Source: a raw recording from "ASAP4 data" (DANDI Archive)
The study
The authors developed ASAP4, genetically encoded membrane proteins whose fluorescence follows membrane potential and which are designed to brighten on depolarisation, and asked whether they allow extended electrical recordings in the brain.

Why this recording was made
It is the one fast two-photon fruit fly recording in the deposit, not a movie chosen to show an event. The fly is a 5-day-old female; no stimulus is recorded. The file does not name the indicator, genotype, cell type or brain region; ASAP4 is inferred from the deposit. Top panel: fluorescence of a narrow strip of neuronal processes, fixed contrast, gamma 0.7. Bottom panel: dF/F against each pixel's median in this clip, from -15% (black) to +15% (white), mid-grey meaning no change; tissue movement also appears here. The clip is a 29.9 s excerpt (raw frames 7741-13140 of 77971). Frames taken at 180/s were averaged 18 at a time to 10/s, so fast voltage events are blurred. The stored frames look already denoised; motion and bleaching were not corrected. Spatial scale is not recorded, and the view may be rotated or mirrored.
Question for this recording: does fluorescence in the processes change over time without a recorded stimulus, and can any change be told apart from tissue movement?

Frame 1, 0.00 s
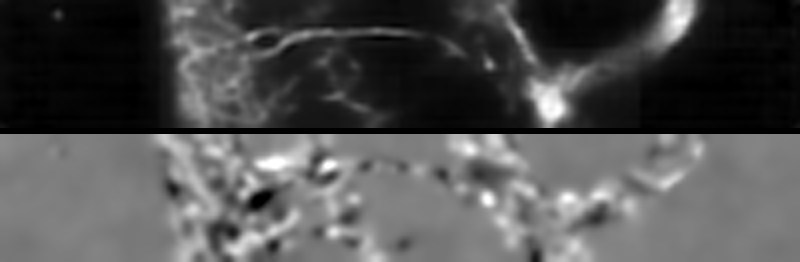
These are fly neurons whose branches carry a membrane-bound fluorescent reporter, probably ASAP4. A fine, mesh-like arbor fills one end of the strip, and a thin neurite runs from it, divided around a small gap near the arbor. It heads toward a much brighter node, where a thin process and a thick, curved one meet. Whether these parts belong to one cell cannot be told from a single plane; the thick process may be a bundle, and the node a branch point or a process turning through the plane.

In fly neurons generally, synaptic input and intrinsic conductances shift membrane potential even without a stimulus, and the shifts spread passively along neurites or trigger spikes. In ASAP indicators, a voltage-sensing domain moves with the membrane field and alters the attached GFP; in ASAP4, depolarisation brightens it. Resting brightness mostly reflects how much labelled membrane is in focus, so the bright node need not be depolarised.

A slow voltage change should move connected membrane in the same direction. Here small gains and losses of opposite sign sit side by side, and averaged over the arbor or the neurite they nearly cancel. Such a mosaic could be photon noise smoothed into blobs by denoising, or slight tissue displacement; one frame cannot say which. Only a change shared across whole branches would be informative.

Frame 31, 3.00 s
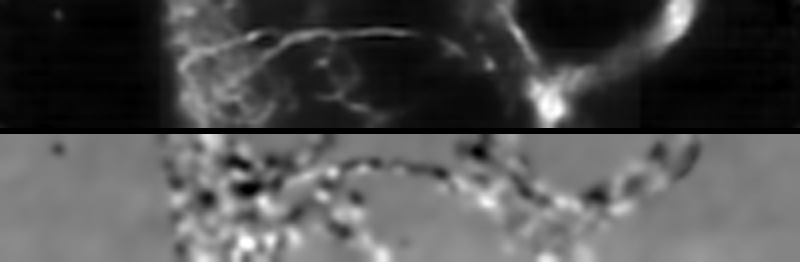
The neurons hold a steady overall fluorescence over these three seconds, giving no sign of a sustained voltage shift. Averaged over its whole area, the arbor stays within about 4% of its median, and the bright node within about 3%. The thin neurite's middle is down about 7% near 3 s while its arbor end is unchanged. That is little more than its usual flicker, so it cannot be called a hyperpolarisation.

The local gains and losses do not last. A patch is largely replaced by an unrelated one within about two tenths of a second, as expected of photon noise blurred by denoising, and the arbor and node hold their place to well under one recorded pixel. Sideways sliding of the tissue therefore explains very little of the mosaic. The neurite's two strands keep the same gap between them when frames are averaged, so their apparent joining and parting is probably noise rather than remodelling or a new plane. Brief or small voltage changes could still be hidden.

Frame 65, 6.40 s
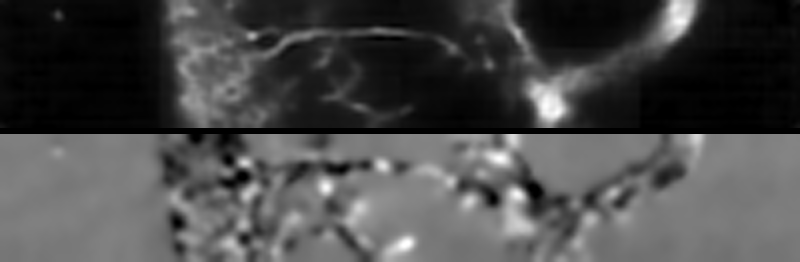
The arbor begins to lose fluorescence near the end of this interval, and its upper part leads. Until about 5.5 s the arbor average stays close to its median. The upper arbor is then down about 3% at 5.8 s and 8% by 6.1 s, while the lower arbor has not changed until about 6.4 s, when it is down about 3%. If the reporter is ASAP4, this could be the start of a hyperpolarisation, or a loss of excitatory drive, beginning in one set of branches.

The thin neurite has barely started to follow, averaging about 3% down at 6.4 s. The thin process and node also dip around 5.8 s, by about 6% and 2%. The curved process sinks slowly to about 3% below its median, so part of the loss is not confined to the arbor.

The tissue does not slide sideways as this begins. A slow change of depth, or something passing over the arbor, remains possible. The isolated spot outside the arbor flickers from frame to frame and is too faint to act as a marker of movement.

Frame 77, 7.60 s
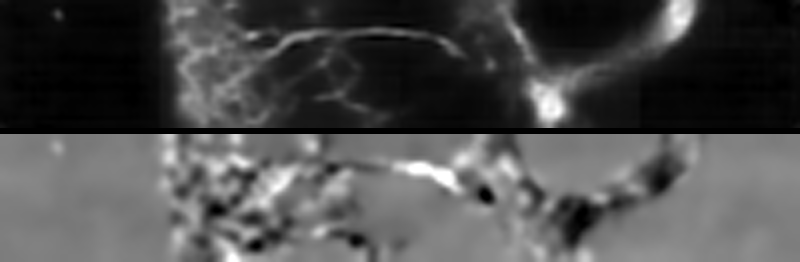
The arbor and thin neurite dim together and recover, the first change shared across whole branches. The arbor average reaches about 12% below its median at 6.9 s and is back within about 1% by 7.6 s; around the trough some 95% of the arbor's area is below median. The neurite bottoms at the same time, about 16% down, and the side branch loses about 9%. If the reporter is ASAP4, a hyperpolarisation lasting about a second, from inhibition or a lapse in excitation, would look like this.

Several features resist a simple movement account. Averaged frames keep the same branches, the arbor's fine detail is as sharp as before, sideways shift is negligible, and bright and faint parts of the mesh lose nearly equal fractions. The upper arbor, which began first, also recovers first.

Voltage is still not proven. The node and curved process are about 3 to 5% down as well, though the curved process stays down after the arbor recovers, so it follows a different, slower course. A small change of depth or overlying tissue shading the arbor could also dim it evenly. At 7.6 s the neurite's nodeward end brightens sharply, by about a quarter, as the arbor returns.

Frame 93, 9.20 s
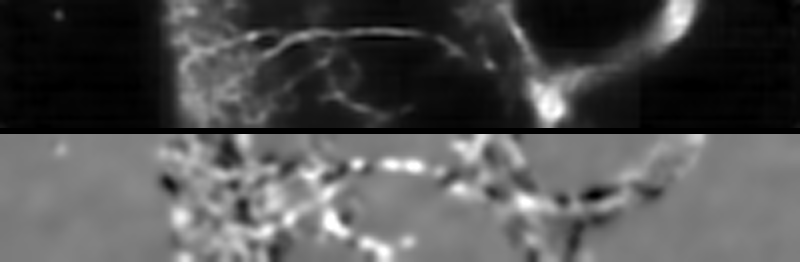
The neurite's nodeward half and the side branch's tip gain for most of this interval while the curved process and node stay dim, so the strip splits into parts changing in opposite directions. The nodeward half averages about 14% above its median and the tip about 11%, each near 20% at 8.8 s. The curved process reaches its lowest value, nearly 7% down, at 8.3 s. The arbor average has returned to baseline, and the neurite's middle and arbor end change little.

A depolarisation of the neurite would be expected to include its arbor end if the membrane is continuous. Here the gain is confined to two separate faint stretches where branches end or fade out of the plane. This is also when the view of the neurite and node departs most from its usual pattern. A slow, slight change of depth, bringing those stretches into better focus and the curved process partly out of it, is therefore the likelier cause. Its slow time course differs from the brief dimming just before it. Local voltage differences remain possible.

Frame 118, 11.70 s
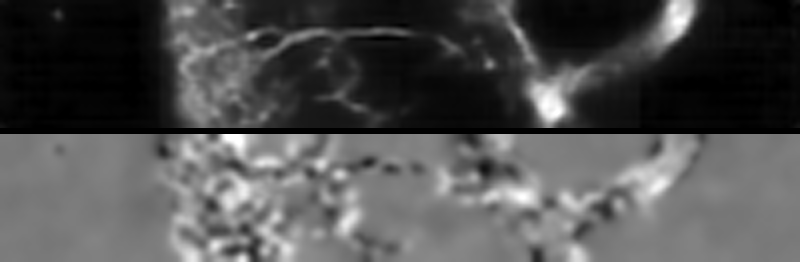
The strip drifts back from the state of the previous interval, while the arbor stays near its resting brightness. The neurite's nodeward half falls from about 13% above its median at 9.2 s to near zero by 11 s, and the side branch's tip fades over the same period from about 20% above. The curved process meanwhile recovers from slightly below its median to about 3% above by 11.7 s. These opposed, gradual changes fit a slow return of focus better than one neuron's depolarisation ending.

The arbor averages about 2% above its median, and the neurite's middle about 3%. If the reporter is ASAP4, this could be a slight depolarisation after the earlier dimming, but it is within the slow wander of these signals. Frame-to-frame reversals along the neurite are mostly too brief to assign to tilt or voltage. No branch has visibly grown or retracted.

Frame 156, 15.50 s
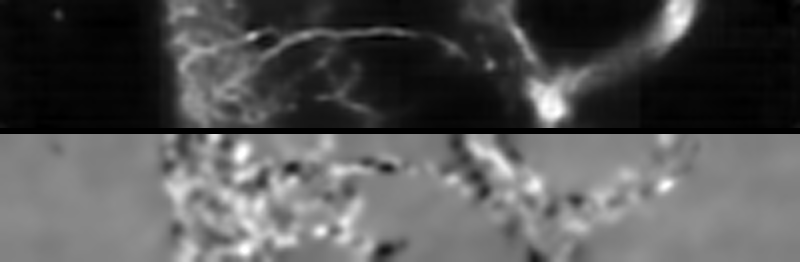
The arbor stays at its resting level throughout this interval, averaging within about 1% of its median, so no voltage shift is shared across its branches. The neurite's arbor end gains about 8% near 12.5 s and its middle about 10% near 13.5 s, each for a few tenths of a second and without the rest of the neurite. If the reporter is ASAP4, a brief local depolarisation is possible, but gains this short and separate are hard to tell from noise.

The steadier change is slow. The curved process sits about 2% above its median, reaching about 5% at 12.7 s, and the node is slightly raised, while the side branch's tip averages about 6% down and the neurite's nodeward half about 4% down. This is the reverse of the pattern near 8.8 s, with the same parts opposed, as expected if a slow change of depth has gone the other way. A small depolarisation of the curved process as a separate cell cannot be excluded.

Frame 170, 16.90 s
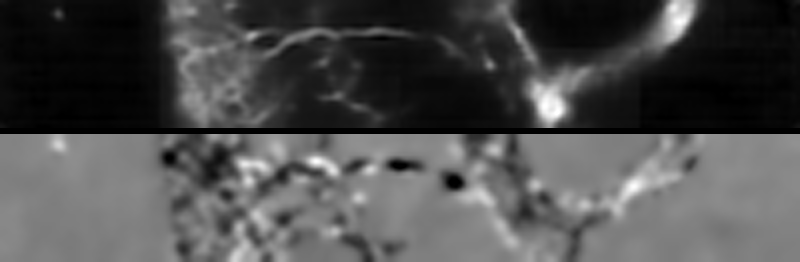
The arbor begins a second loss of fluorescence, again led by its upper part. It is at its resting level until about 16.1 s. By 16.5 s the upper arbor is down about 5% and the lower about 2%; by 16.9 s they are down about 8% and 3%. If the reporter is ASAP4, this fits a hyperpolarisation, or fading excitation, reaching different branches at different times.

The neurite does not yet move as one. Its nodeward half drops abruptly by about 16% at 16.8 to 16.9 s, while its arbor end is still near its median. A single voltage shift in one continuous process should not leave such a contrast, so local focus or noise probably contributes, or separate processes overlap.

The node and curved process stay within about 3% of their medians, with no matching gain across the curved process. The loss is therefore not a dimming of the whole strip, as a fall in laser power would be. The arbor has not shifted sideways.

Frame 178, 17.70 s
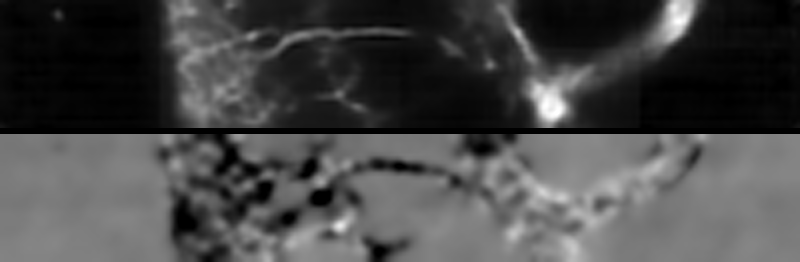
The arbor and thin neurite reach a second shared dimming, about 10.6 s after the first trough. The arbor average falls to about 11% below its median at 17.5 s and the neurite to about 17%, with some 97% of the arbor's area below median around the trough. If the reporter is ASAP4, this is a strong candidate for hyperpolarisation. The node stays at its median and the curved process is at most about 3% above it, so the loss belongs to the arbor's side of the strip.

Simple movement explains little of the arbor's loss. Its bright and faint parts lose nearly equal fractions, its fine detail stays as sharp, and it does not shift sideways. The neurite is less clean: its nodeward half is dimmest, about 24% down at 17.3 s, and its pattern is somewhat altered, so a change of focus probably adds to the loss there.

Order also limits the voltage reading. The upper arbor leads, the lower arbor follows, and the neurite's arbor end falls only from 17.2 to 17.3 s. In a fly visual neuron the membrane time constant is about 5 ms [PMC3747245], so passive spread in one small cell should not take tenths of a second. Several cells driven in sequence could do this; so could tilt, or shade from tissue above.

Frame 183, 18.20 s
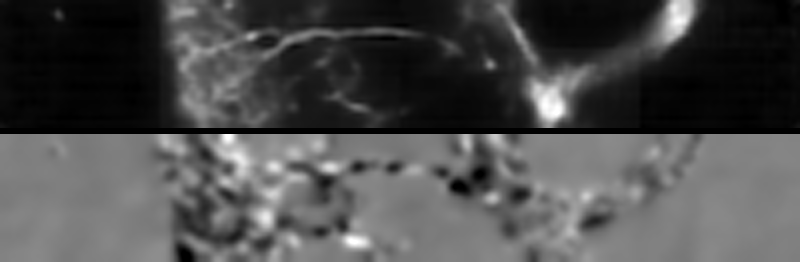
The arbor recovers in the same order in which it dimmed. Its average is still about 8% below its median at 17.9 s and 4% below at 18.2 s. By then the upper arbor is within about 1% of its median but the lower arbor is still about 6% down. The mesh does not return to rest within a few tenths of a second; its mixed look is local grain on top of a remaining shared loss.

The neurite recovers unevenly: its arbor end is back by 18.2 s, while its middle stays about 9% down and its nodeward half about 5%. The side branch lags most, about 10% down at 17.9 s, and its faint tip over 20% down.

If the reporter is ASAP4, this could be several branches or cells leaving hyperpolarisation at different times. A single passive voltage shift would be more nearly simultaneous. A shadow or slight tilt passing across the tissue would also produce an ordered recovery, so the cause remains open. The node and curved process stay within about 3% of their medians.

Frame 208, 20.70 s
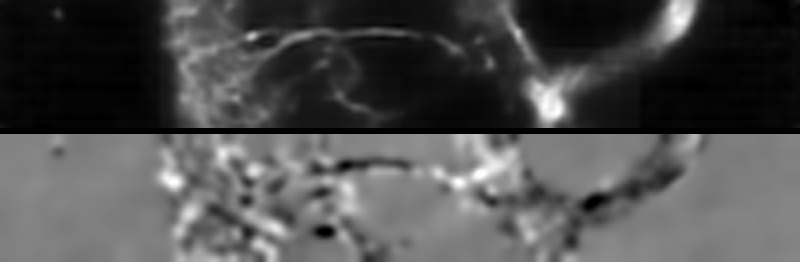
The arbor completes its recovery and then rests. Its average is about 2.5% below its median at 18.6 s and within about 1% from 19.0 s, with the lower arbor again last, still about 2% down at 19.0 s. The whole event, from the upper arbor's first loss to full recovery, has taken about two and a half seconds, longer than the brief dips of single frames.

Afterwards no change is shared across the arbor and neurite. The neurite's middle is modestly raised near 19.0 to 19.5 s and about 6% down near 20.6 s, while its nodeward half is about 11% down at 19.0 s and close to its median at 20.6 s. If the reporter is ASAP4, these could be small local voltage changes, but they are brief and within the usual variation of these thin stretches. The side branch's tip is about 20% down near 20.0 s, while the branch nearer the neurite has mostly recovered. That favours the faint tip lying partly out of focus. The curved process begins to sink, to about 3% down at 20.6 s.

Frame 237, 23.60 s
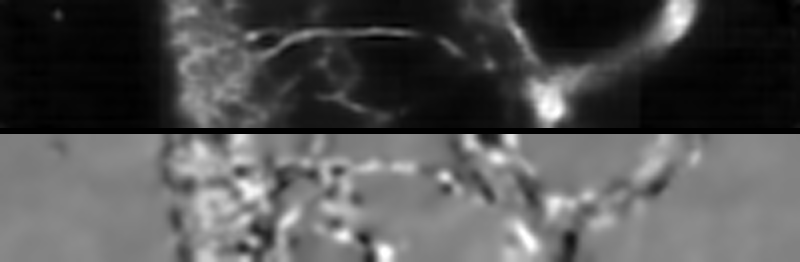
The arbor remains at rest while the neurite's nodeward half and the side branch's tip slowly brighten again. Averaged over the mesh, the arbor is only about 1% above its median at 23.6 s, no more than its ordinary wander, so a broad depolarisation is not shown. The finer-looking mesh at that moment is local grain; averaged frames show the same branches.

The nodeward half averages about 7% above its median over this interval, with a peak near 22.0 s, and the tip about 12%. The curved process and node are about 2% below theirs. The same opposed changes appeared around 8.8 s, after the first shared dimming. They again join separate faint endings with a loss in the curved process, which fits a slow shift of focus. If the reporter is ASAP4, opposed voltage changes in separate cells are possible, but the neurite's middle and arbor end average no gain, which counts against a depolarisation of the whole neurite.

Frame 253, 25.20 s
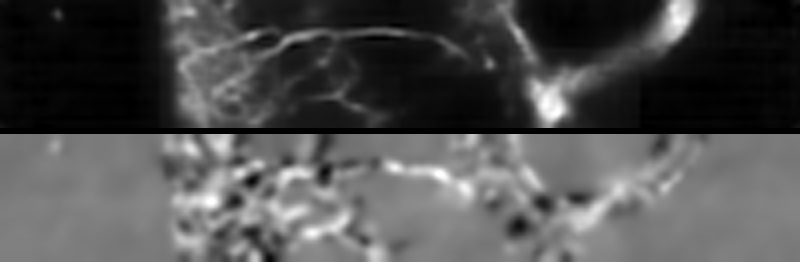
The arbor stays at its resting level, averaging within about 1% of its median, so no depolarisation begins or ends here. The strand entering the upper arbor appears in averaged frames both before and during this interval, so its apparent return is not evidence that new branches have come into focus.

The slow pattern of the previous seconds now reverses. The curved process climbs from slightly below its median to about 2% above by 25.2 s, the node returns to its own, and the side branch's tip falls from about 19% above its median at 24.0 s to near or below it. This is again the gradual, opposed change expected of focus drifting.

The neurite's nodeward half is less orderly, about 6% down at 24.6 s and about 15% up at 25.2 s, while the middle and arbor end stay near their medians. If the reporter is ASAP4, the last gain could be a local depolarisation, but a short stretch changing alone is better explained by focus or noise.

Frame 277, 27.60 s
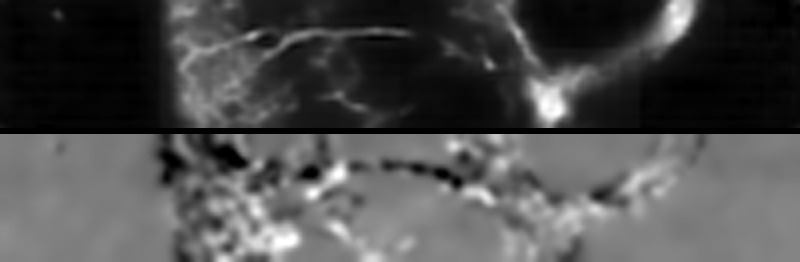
The arbor starts a third loss of fluorescence at the end of this interval, once more from its upper part. Before that it is at or slightly above rest, and the neurite gains about 6% near 25.8 s, together with the side branch. If the reporter is ASAP4, that could be a small shared depolarisation, though the arbor rises by only about 2%.

At 27.4 s the upper arbor is about 3% below its median while the lower is unchanged; at 27.6 s they are about 10% and 2% down. The neurite has begun to follow, with its nodeward half about 16% down. The contrast between a dark upper and brighter lower arbor is therefore a difference in timing, as in the two earlier events. It suggests that the branches are driven, shaded or tilted in sequence rather than belonging to one passive unit.

The side branch's tip and the neurite's nodeward continuity do not trade places from moment to moment; over seconds they tend to rise and fall together. No rocking is therefore shown. The curved process stays within about 4% of its median.

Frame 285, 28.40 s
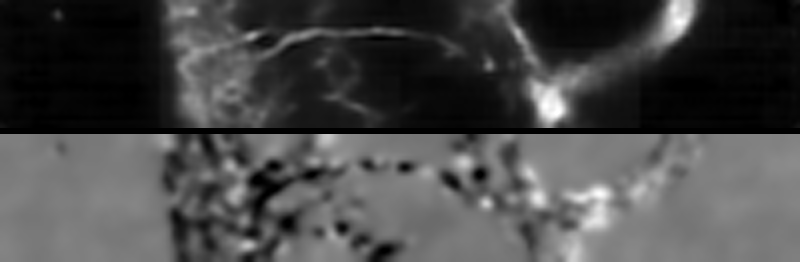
The arbor and thin neurite dim together for a third time, with the arbor's trough near 28.2 s, about 10.7 s after the second. The arbor average falls to about 9% below its median and the neurite to about 14% at 28.1 s. The lower arbor catches up with the upper, so that by 28.4 s both are 8 to 9% down. If the reporter is ASAP4, a recurring hyperpolarisation would fit. Three events at nearly equal spacing suggest a slow rhythm, though three are too few to establish one.

The node and curved process again stay within about 2% of their medians. The arbor's sharpness and position do not change, and bright and faint branches lose nearly equal fractions, as in the earlier events. This argues against a sideways slip or a simple blur, but not against a small, recurrent change of depth or a moving shadow. In living flies, rhythmic body movements can displace the brain or the tissue above it, so a rhythm alone does not mark an electrical origin.

The side branch is late, still near its median at 28.1 s and about 9% down at 28.4 s.

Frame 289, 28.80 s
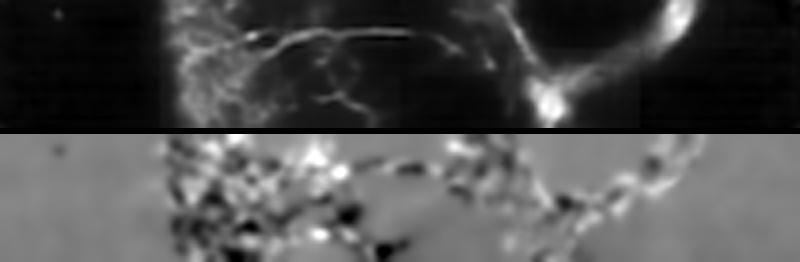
The arbor begins to recover, upper part first, as after the two earlier dimmings. Between 28.4 and 28.8 s the upper arbor rises from about 8% to 2% below its median, while the lower arbor moves only from about 9% to 7% below. The neurite recovers faster, from about 8% below its median to its resting level by 28.8 s. The side branch remains about 6% down and its tip about 25% down.

The repeated sequence is informative. Across the clip the lower arbor trails the upper by about 0.4 s, both falling and rising. If the reporter is ASAP4, this could reflect different cells, or different branches driven by different inputs, passing through hyperpolarisation in turn. In one small, passive neuron the lag should be far shorter. A tilt or shadow crossing the tissue in the same direction each time would also produce it, so uneven recovery does not decide between voltage and movement.

The curved process and node stay within about 2% of their medians.

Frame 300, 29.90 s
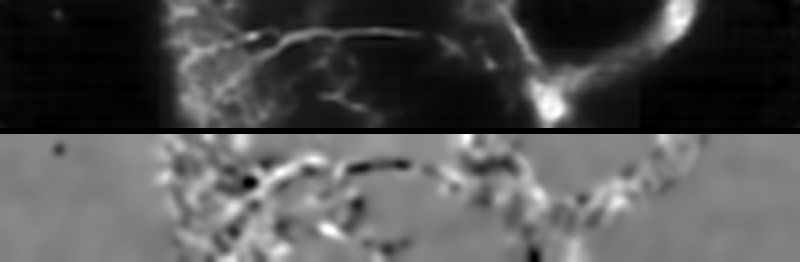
The arbor returns nearly to rest by the end of the clip, its lower part last again: about 4% below its median at 29.2 s and 1% below at 29.8 s. The neurite as a whole is also near rest, with its middle about 8% down and the arbor end and nodeward half about 1% above. If the reporter is ASAP4, the dim middle could be a local hyperpolarisation, but one short stretch changing alone for a few frames is more likely focus or noise. The side branch still wavers, about 7% down at 29.6 s.

The main processes look the same as at the start, so the neurons show no lasting change in form, and there is no progressive loss of fluorescence beyond a percent or two.

Fluorescence therefore does change without a recorded stimulus. The shared dimming of arbor and neurite, seen three times, is a real change above the noise and is not a sideways slip. This excerpt still cannot prove that voltage causes it. A voltage-insensitive reference signal, or electrical recording at the same time, could test it.

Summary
The fly neurons carry a membrane reporter, probably ASAP4, which would turn depolarisation into brighter fluorescence. A fine arbor gives way to a thin neurite heading toward a bright node and a thick, curved process; whether these belong to one cell is unknown. In fly neurons generally, synaptic input and intrinsic currents shift voltage without a stimulus, and slow shifts spread through connected membrane.

The main event is a dimming shared by arbor and neurite, seen three times, with troughs near 6.9, 17.5 and 28.2 s. Each time the arbor loses about 9 to 12% of its fluorescence, spends about a second below half its loss, and recovers. The lower arbor trails the upper by about 0.4 s. A second, slower pattern raises the neurite's nodeward half and the side branch's tip while the curved process dims (about 8 to 10 s and 21 to 24 s); this probably reflects drifting focus. Most small local gains and losses fade within about 0.2 s and are probably denoised photon noise. The same processes remain at 29.9 s, so there is no obvious remodelling.

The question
Yes, fluorescence changes without a recorded stimulus; telling it from movement succeeds only in part. The three shared dimmings stand well above noise. The node and curved process stay near their medians in the second and third, so laser power is not the cause. The arbor does not slip sideways, keeps its sharpness, and loses nearly equal fractions in bright and faint parts. That makes a hyperpolarisation the leading electrical reading. It is not proven: a slight change of depth or shade from overlying tissue could dim the arbor evenly, and in fly larvae movements of brain and intervening tissue are known to confound such signals [PMC12214772]. The 0.4 s lag is too long for passive spread in one small cell, given a membrane time constant near 5 ms in a fly visual neuron [PMC3747245]. It fits several cells in sequence, or a tilt or shadow crossing the tissue. Averaging to 10/s also hides fast events.

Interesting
1. The dimmings recur about every 10.6 s. This could be a slow network rhythm; fly sleep-control neurons alternate spontaneously between depolarised and hyperpolarised states, but faster, at 0.2 to 1 Hz [PMC13724273], and this cell type is unknown. A rhythmic body movement could do the same. Confidence that the dimmings are real is high, in an electrical cause moderate to low, and in a true rhythm low with three events. The rest of the recording, a voltage-insensitive second label and electrical recording would test it.

2. The arbor's upper part leads in all three events, falling and recovering first. Several cells with different inputs could share the arbor. Confidence in the order is high, in this cause low; single-cell labelling would decide.

3. The neurite's nodeward half and the side branch's tip rise and fall together over seconds, opposite to the curved process. Growth is very unlikely; slow focus drift is likely. Fast volumetric imaging alongside body-movement recording could confirm it.

